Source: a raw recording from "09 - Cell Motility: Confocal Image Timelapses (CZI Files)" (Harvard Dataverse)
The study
Live cells with a constitutive red fluorescent reporter were imaged hourly in hydrogels (3D culture inferred). Species, cell type and gel composition are not stated. The conditions are Control, Stiff and CondMed (inferred: untreated, gel stiffening, conditioned medium), each with three gels and three fields per gel, in four sessions on 17-20 May 2023.

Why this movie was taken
It is one of many recordings collected to track cell motility across conditions. This one is Control, gel 1, field 2. Left (grey): red reporter, maximum projection of 27 confocal planes (nominal step 5.67 µm), 10x/0.30. Right: the same signal in red over brightfield (middle plane only), used by the authors to track gel drift. Each panel shows the same 639 µm field, 1.07 µm/pixel. Ten frames, 1 h apart, labelled hours 15-24; what hour 0 marks is unknown. Fluorescence is smoothed, gamma 0.65, brightest parts saturated. Drift is uncorrected, so motion shared by the whole field is gel or stage drift. Cells may brighten or fade by changing depth, and brightfield also shows objects outside the imaged depth. Large round outlines are unidentified.

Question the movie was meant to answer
Do cells in a control hydrogel move or change shape over these hours, and how much, apart from drift?

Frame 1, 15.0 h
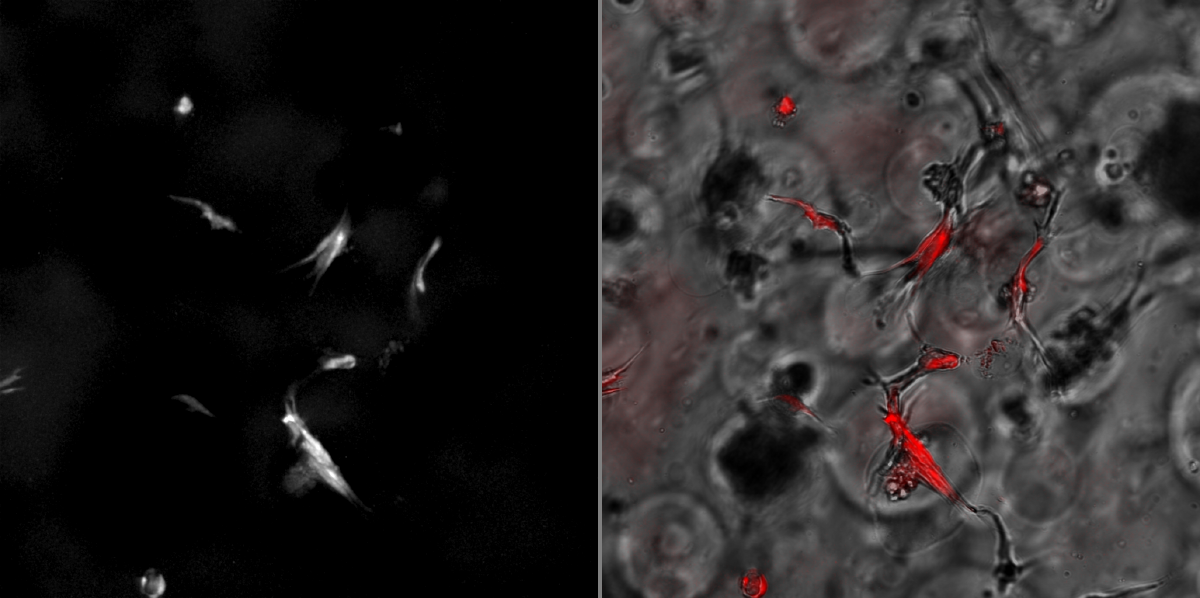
These are living cells in a soft gel, probably embedded in 3D, each constitutively making a red reporter that shows where the cell body lies rather than what it is signalling. In other 3D cultures, mesenchymal-type cells push out actin-driven protrusions, grip the matrix through integrins and contract with myosin; they advance only if the rear releases and the matrix opens or is degraded. This untreated control tests how much of that cycle runs without stiffening or conditioned medium.

By hour 15 most labelled cells have already spread and polarised. They are spindles with tapered or forked ends, the largest about 130 µm long, so they have evidently found adhesion and room to extend. Lengthwise streaks inside several cells suggest tensed actin bundles, though the reporter's target is not stated. Several cells curve along the large round outlines, which may be gel particles or voids that guide them. Brightfield shows thin processes continuing past the reporter signal, possibly dim extensions or unlabelled neighbours, linking some cells into chains. Two compact, rounded cells are unspread, dividing or dying, and a granular, weakly labelled cluster beside the largest spindle may be a dying cell or debris. One frame shows polarity, but not migration.

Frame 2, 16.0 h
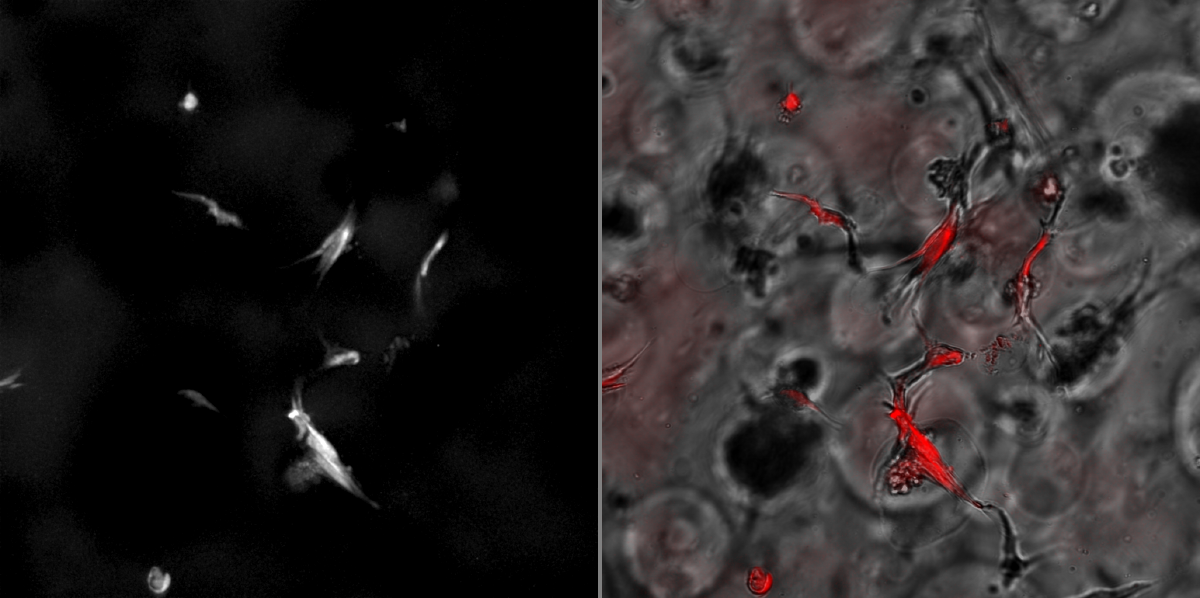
Over this hour most spread cells hold position, while the right-hand spindle begins to shift its body along its own strand. The field moves together by about 7 µm, which is gel or stage drift; once that is removed, the largest and central spindles keep their tips, so their adhesions and contractile tension are probably near balance.

The right-hand spindle differs. The blunt lower end of its labelled body draws up by about 13 µm while its upper end hardly moves, so the body shortens toward the rounded body at the top of the chain. This looks like rear retraction, probably driven by actomyosin, along a process that stays in place; a change in depth could exaggerate it.

Above the largest spindle, the small cell's reporter shows further into its upward process. All labelled cells look brighter this hour, however, so faint arms are easier to see and this need not be cytoplasm moving. At the bend below, the longer of two side projections has withdrawn or left focus. The weakly labelled rounded body moves about 4 µm beyond drift; its brightening is also part of the general rise. The granular clusters persist, which fits debris or dying cells without showing a death.

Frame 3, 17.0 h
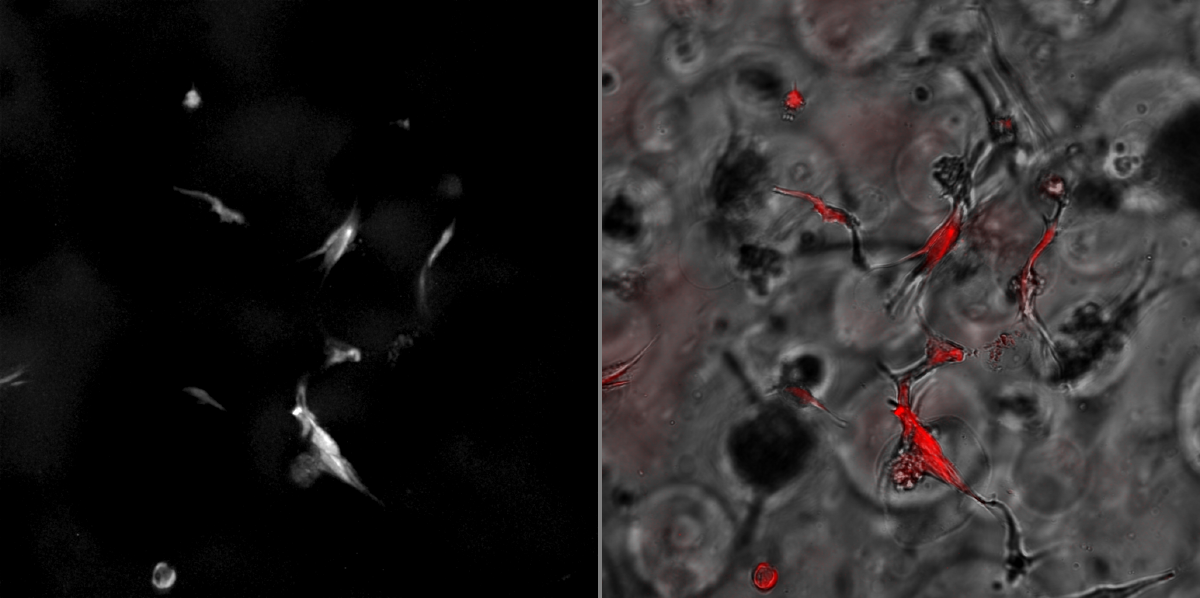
The right-hand spindle is now the most mobile labelled cell. Beyond a shared shift of about 5 µm, the lower end of its labelled body draws up by another 13 µm and a fine tip extends roughly 7-10 µm toward the rounded body. Retraction behind with a smaller advance in front is the pattern of a migration step, although the cell shortens more than it advances and its strand stays behind. In fast invasive cells in 3D matrix, the rear likewise moves forward as an active step (PMC6863396); whether the same machinery acts here is unknown.

The largest and central spindles keep their outlines and do not migrate. The small cell above the largest spindle reshapes: its far end, next to the granular cluster, draws back about 3 µm while its reporter fills a fuller triangle at the base of its upward process. Retreat on one side with filling on the other favours cytoplasm shifting within the cell. At the bend below, a short process reaches roughly 10-15 µm further outward in brightfield, probably actin-driven unless it tilted into focus. A large out-of-focus body, probably a cell, shows a straight arm about 50 µm long.

The lower compact cell changes from a crescent to a nearly complete ring, turning or reorganising without spreading. The rounded body moves only about 3 µm beyond drift.

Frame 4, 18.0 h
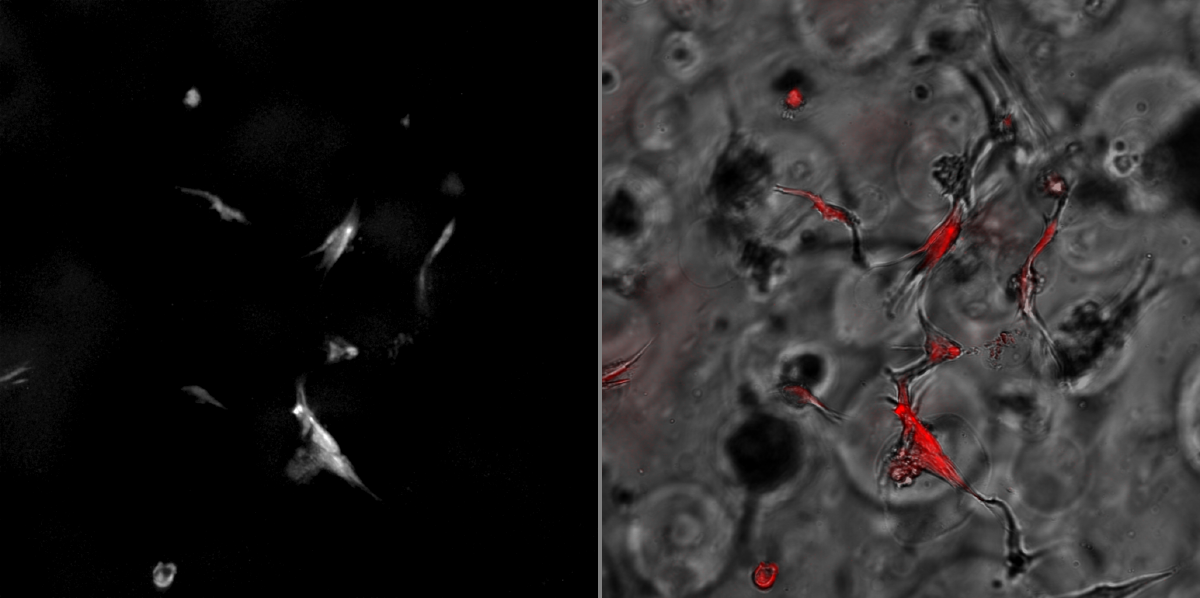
The cells are probing and reshaping, and with only about 2 µm of shared shift, local changes are easy to separate from drift. The small cell above the largest spindle has a new, thin, straight process, roughly 35 µm long, reaching sideways from its base. This is probably an actin-rich protrusion testing for an adhesion, unless an existing one tilted into focus. On its opposite side, its end draws back another 3 µm. Meanwhile the process at the bend below pulls back by about 10 µm and ends bluntly, so last hour's extension did not hold, perhaps because its tip failed to anchor.

The right-hand spindle continues its step more slowly: the rear of its labelled body rises about 6 µm and its front about 4 µm. Over three hours its rear has drawn up by roughly 30 µm and its front has advanced by only about 12 µm, so much of the movement is shortening.

The upper compact cell remains unspread. Its faint spike is no longer visible, but all labelled cells dim this hour, so retraction is not established. The large out-of-focus body's long upper arm is no longer seen. A dark, out-of-focus object near the upper compact cell shifts about 25-30 µm beyond the field; it could be an unlabelled cell or loose material.

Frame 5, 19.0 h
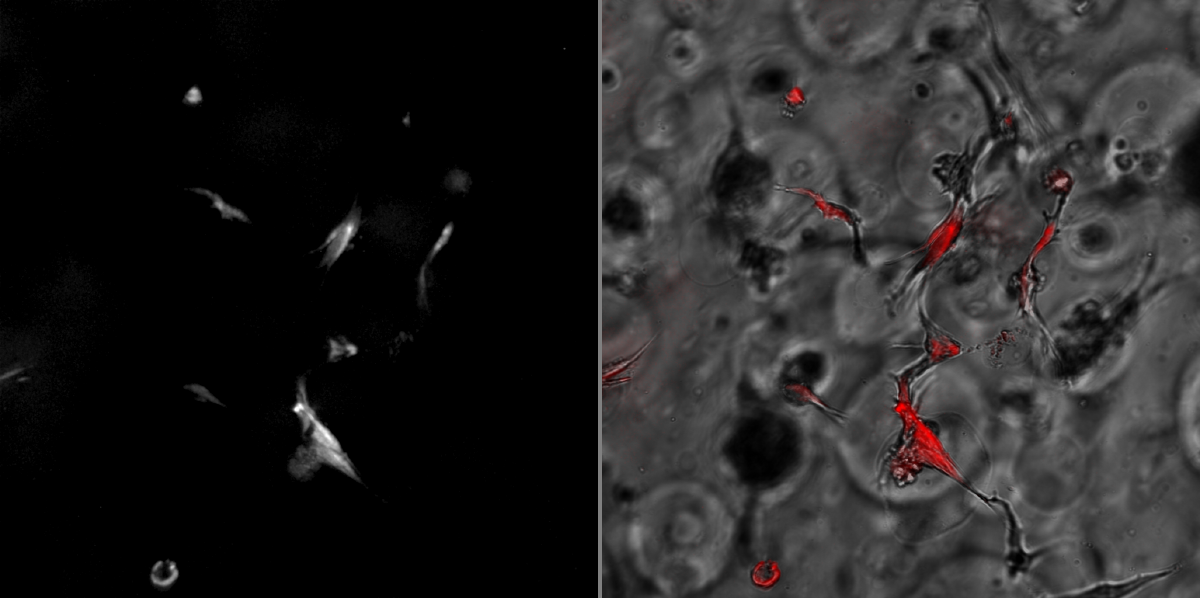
The cells are remodelling individual processes while most bodies stay anchored; shared drift is again only about 2 µm. The small cell above the largest spindle keeps its thin sideways process at about the same length, roughly 35 µm, so it is more than a passing filopodium and may have gained an adhesion. The bend below retracts another 10 µm or so into a rounded corner, consistent with a poorly anchored protrusion being absorbed.

The central spindle is gradually withdrawing from the upper-left chain. Reporter has receded along its side process since 16 h, and in brightfield the process is now thinner and ends short of the chain. This is probably a weakening contact, though the general dimming and focus could contribute.

At the right-hand chain, the spindle's upward step has nearly stopped, while the rounded body moves about 6 µm beyond drift, onto the end of the process that previously projected past it. It may be moving along that process or being pulled. A short side spur below is clearer.

The dark object near the upper compact cell moves back by about 20 µm, reversing last hour's shift. Such back-and-forth motion fits a loose or floating object better than directed migration. Another out-of-focus object appears beside the right-hand spindle.

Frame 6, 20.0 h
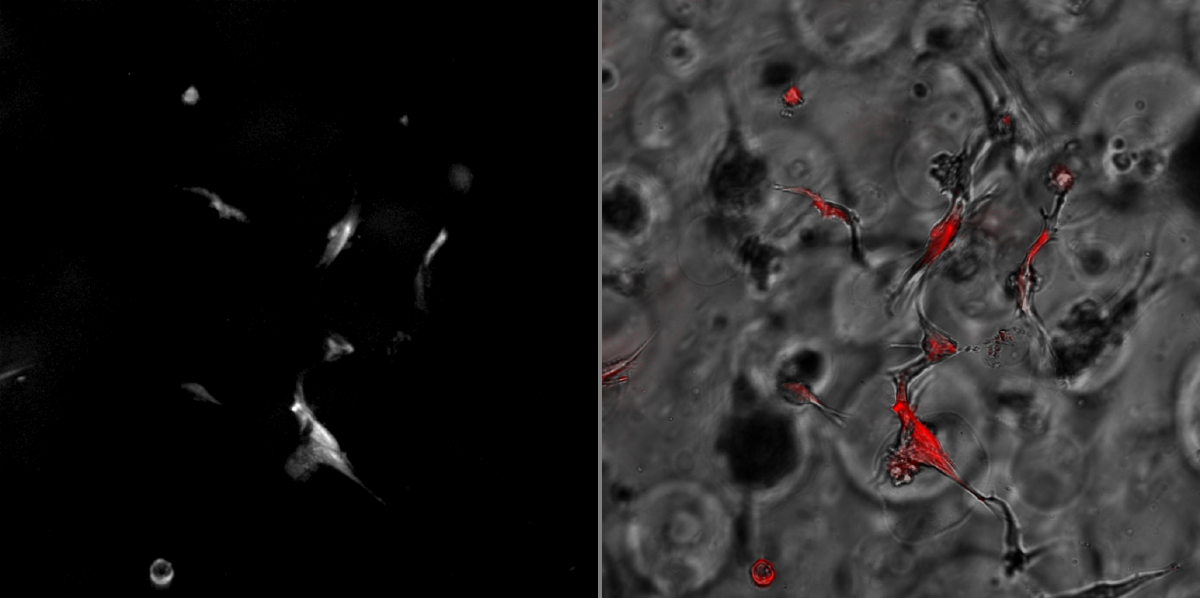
The central spindle has pulled in the side process that reached toward the upper-left chain. The process, already short of the chain at 19 h, leaves only a faint trace in brightfield, and its labelled base is replaced by a rounded lobe on the spindle's flank. That lobe makes retraction likelier than a focus change alone, although all labelled cells are also dimmer. The adhesion probably failed, letting myosin draw the process back into the body. The body barely moves in response, so its other attachments must still hold it.

At the right-hand chain, the spindle gives back part of its earlier step: both ends of its labelled body slide down by about 8 µm. The rounded body moves about 6-7 µm the other way, beyond a small shared shift. The unlabelled stretch between them therefore lengthens, suggesting that the strand is stretched or that cytoplasm is withdrawing from it, and the side spur grows longer. If the two are mechanically linked, the recoil may mean that the spindle's upper hold slipped.

The small cell keeps its sideways process, with the tip nearly fixed, supporting an anchored protrusion. Cells are exchanging contacts, and the one partial migration step has not been sustained.

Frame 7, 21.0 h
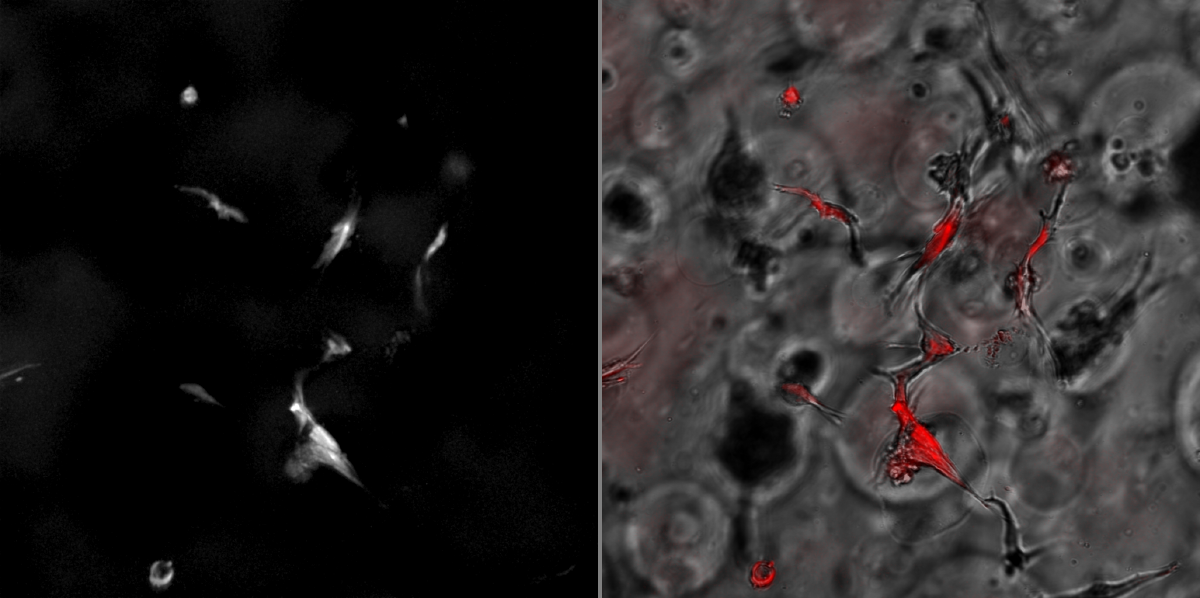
The cells are again exchanging processes around bodies that mostly hold their place, with only about 1 µm of shared shift. The small cell keeps its straight sideways process, now present for four consecutive hours, which supports an anchored protrusion. Below it, a separate wedge-like process about 25 µm long reaches out from the bend, probably by actin-driven growth unless it tilted into focus.

The small cell's opposite end has drawn back by about 10 µm since 15 h, and the beaded thread between it and the granular cluster has lengthened. The thread is therefore probably a retraction fibre left as the cell withdraws, not only fragmentation of a process.

A dark strand again spans part of the gap between the central spindle and the upper-left chain. It carries no clear reporter, so it may be a dim new process, the neighbour's process or an old strand back in focus.

At the largest spindle's lower end, the arm has thinned and its labelled tip has slipped several micrometres past the neighbour's process, so that junction may be loosening.

The rounded body at the right-hand chain moves about 11 µm farther from the spindle, its largest hourly shift so far, while the process between them remains. Labelled cells and the background haze brighten together, suggesting an optical or imaging change more than increased reporter expression.

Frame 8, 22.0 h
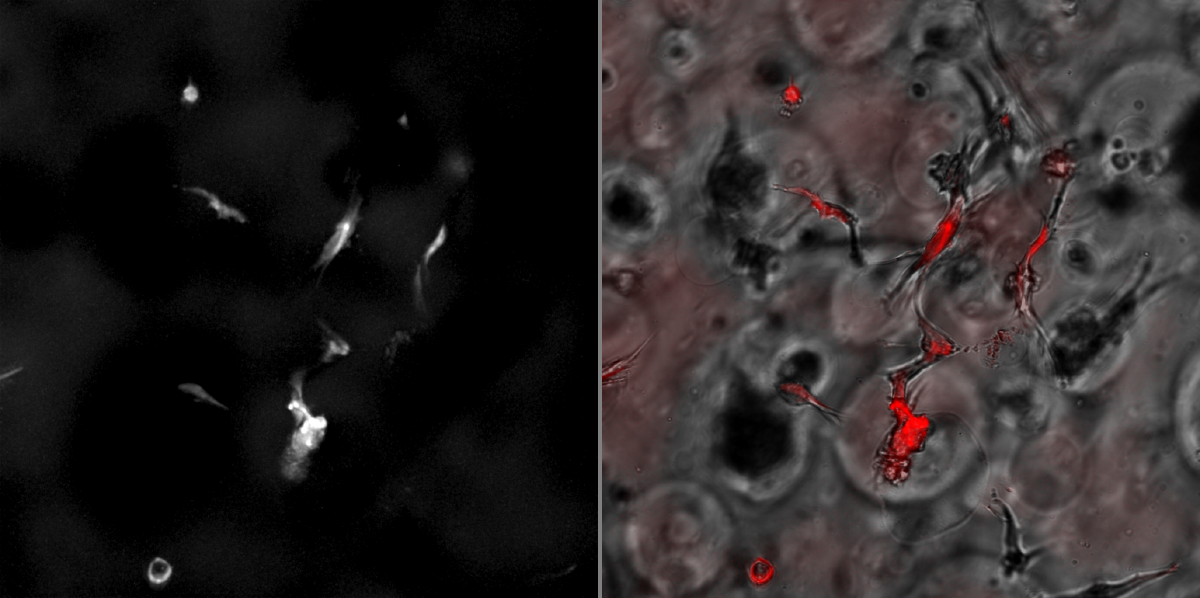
The largest spindle has lost its grip at one end and collapsed toward the other, the biggest shape change so far. With shared shift below 1 µm, its labelled lower arm shortens by roughly 70 µm within the hour, while its upper tip stays nearly fixed. The link to the cell below has broken, and that cell's process ends freely about 10 µm back from the old contact. Probably the lower adhesion or junction failed and stored actomyosin tension pulled the arm in. The streaks give way to a lobed, brighter body lying against the granular signal. Its total signal rises only about as much as in other cells, so it is packed into a thicker shape and not making more reporter. Rounding before division or early death could look similar. This could be the rear release needed for migration, but no new leading process extends yet.

In the same hour, the large out-of-focus body loses its lower arm, at least 35 µm long, and shifts about 8 µm the opposite way, as a released cell would. Focus could contribute.

The bend's sideways process has pulled back to a blunt corner, and the small cell's straight process has become faint near its base. The central spindle's strand again nearly reaches the upper-left chain. Clearer reporter in thin arms fits the general brightening.

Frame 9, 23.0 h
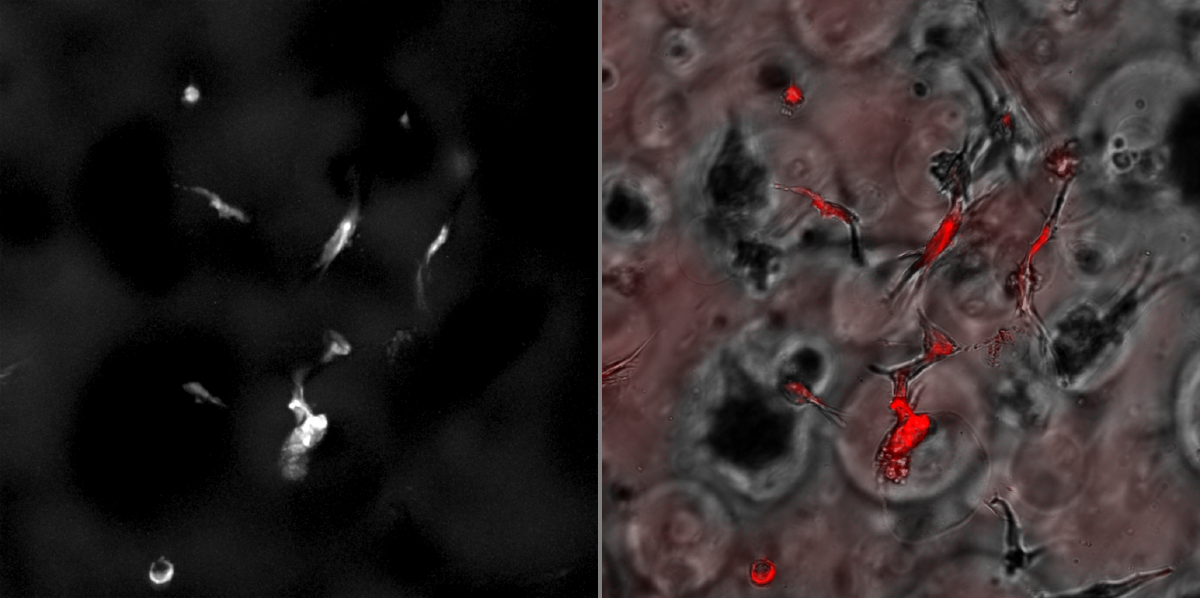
The bend below the small cell sends out its sideways process again. It had been a blunt corner at 22 h and now reaches roughly 25-30 µm with a dark, curled tip, consistent with renewed actin-driven extension along the direction used at 21 h. Repeated growth and loss at one site suggests a persistent protrusive corner whose tip rarely keeps a hold, although tilting through focus could add to the effect.

The curved strand between the small cell and the central spindle blurs over about 15-20 µm near the end of the small cell's arm, while its upper part and both bodies stay in place. Shared drift is only about 1 µm. A partial loss of contrast fits a strand leaving the brightfield plane at least as well as a broken contact. The central spindle's other strand, toward the upper-left chain, ends slightly shorter.

The largest spindle stays collapsed and lobed, with its upper neck intact. It has neither re-extended nor divided, so the 22 h event was a lasting retraction and not a brief flicker. Persistent lobes without full rounding give little support for division, but early death remains possible. The large out-of-focus body stays displaced without its lower arm. Cells still lose and rebuild arms without clear migration of the labelled spindles this hour.

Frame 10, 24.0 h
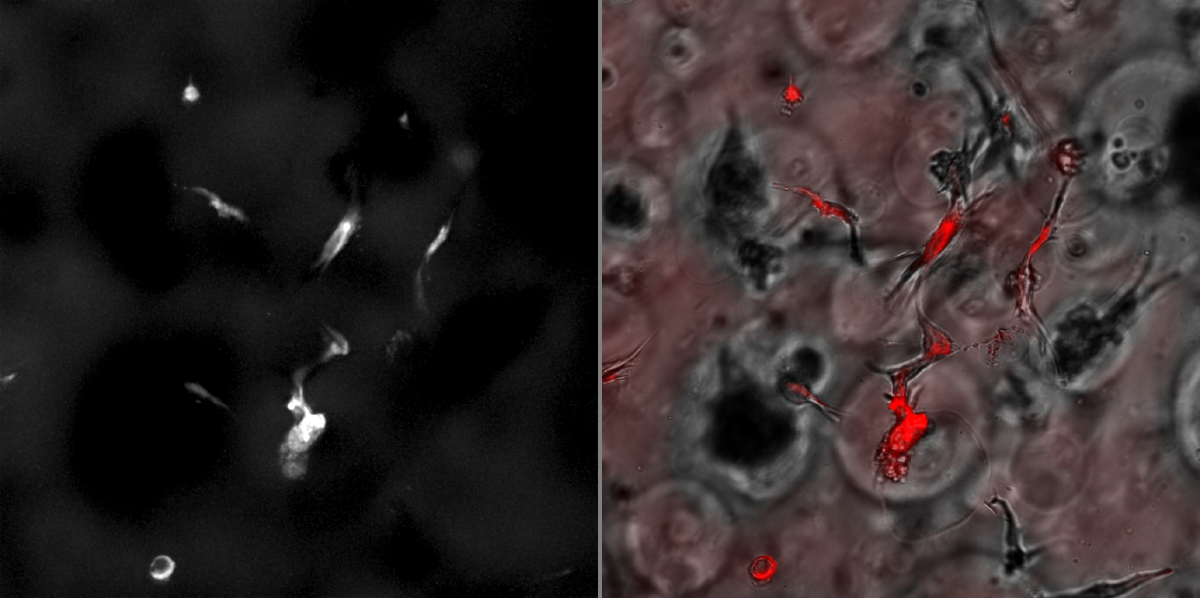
The curved strand from the small cell's upward arm to the central spindle is clear again over its full length, along the same path as before. An unchanged route and fixed ends favour a return to focus over regrowth, so this connection probably held throughout.

With less than 1 µm of shared shift, the right-hand rounded body moves about 7 µm farther from its spindle, while the process between them lengthens. It may be withdrawing, or being pulled, on a stretched tether. The largest spindle remains collapsed, but a short spike stands beside its neck, where a similar one was visible until 18 h. It may be renewed probing or the same structure back in focus. The bend's sideways process persists, and the small cell's straight process remains only as a faint strand.

Across these nine hours, the control cells repeatedly extend, retract and shift arms, and one collapses lastingly. The nearest approach to migration in a labelled spindle is the right-hand cell, which drew its rear up by about 30 µm from 15 to 18 h, then slipped partly back and stayed there. The labelled spindles therefore show local steps and shortening, but no sustained migration beyond drift.

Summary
The spread cells stay anchored by a few processes, probably balancing actin-driven extension and myosin tension against adhesion to the gel and neighbours. At 15 h most labelled cells were already polarised spindles, some in chains and curving along round outlines. From 15 to 18 h the right-hand spindle drew its rear up by about 30 µm while its front advanced only about 12 µm, then slid partly back by 20 h. The small cell above the largest spindle withdrew its far end by over 10 µm, lengthening a beaded thread, probably a retraction fibre. It grew a thin sideways process at 18 h, clear until 21 h and faint afterwards. The process at the bend repeatedly extended and withdrew, and the central spindle pulled in a labelled side process by 20 h; an unlabelled strand returned along nearly the same route from 21 h. Between 21 and 22 h the largest spindle's labelled lower arm shortened by about 70 µm and its link to the cell below broke. Its upper neck held, so one adhesion or contact probably failed under tension. It remained lobed, without division or full re-extension, through 24 h; early death remains possible.

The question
The movie answers this partly. Shape change is clear: arms change by 10-40 µm over hours, and one cell collapses (21 to 22 h, persisting at 24 h). Sustained migration of the labelled spindles is not evident. The field has a net shift of about 15 µm, mostly by 17 h, and most spindle bodies keep their places once this is removed; the right-hand spindle makes one partial step. Two less certain objects move further: the weakly labelled rounded body by about 27 µm beyond drift from 17 to 24 h, and a large out-of-focus body, probably a cell, by about 30 µm from 15 to 24 h. Either may be pulled or passive. Labelled cells and haze dim until 20 h and brighten until 24 h; two other control fields follow the same course, so gains or losses of faint signal are weak evidence of biology. Hourly, flat projections hide depth movement, and one control field cannot show how stiffening or conditioned medium compares.

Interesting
1. The largest spindle collapsed toward its upper end, after its lower tip had slipped along the neighbour's process at 21 h. The weak point may therefore have been their junction or the spindle's own adhesion. In the same hour the large out-of-focus body lost its lower arm and shifted, which may be coincidence or a shared mechanical disturbance. I am confident of the collapse but not its cause. Minute-scale imaging with adhesion and viability reporters, plus myosin inhibition, would separate tension failure from death.

2. The rounded body moved away from its spindle while the process between them lengthened. It could be a tethered migrating cell, a separating daughter or a passive fragment. The displacement is fairly secure; its identity is not. Membrane and nuclear labels, bead tracking of the gel and cutting the tether by laser would test this.

3. The lower compact cell stayed unspread for nine hours. Its centre held some reporter at first and looked hollow from 19 h, while gaps in its rim opened and closed. A large vacuole, a nucleus excluding the reporter or a dying cell could explain this. I am confident of the pattern only. Nuclear, lysosomal and death dyes at higher magnification would distinguish these.

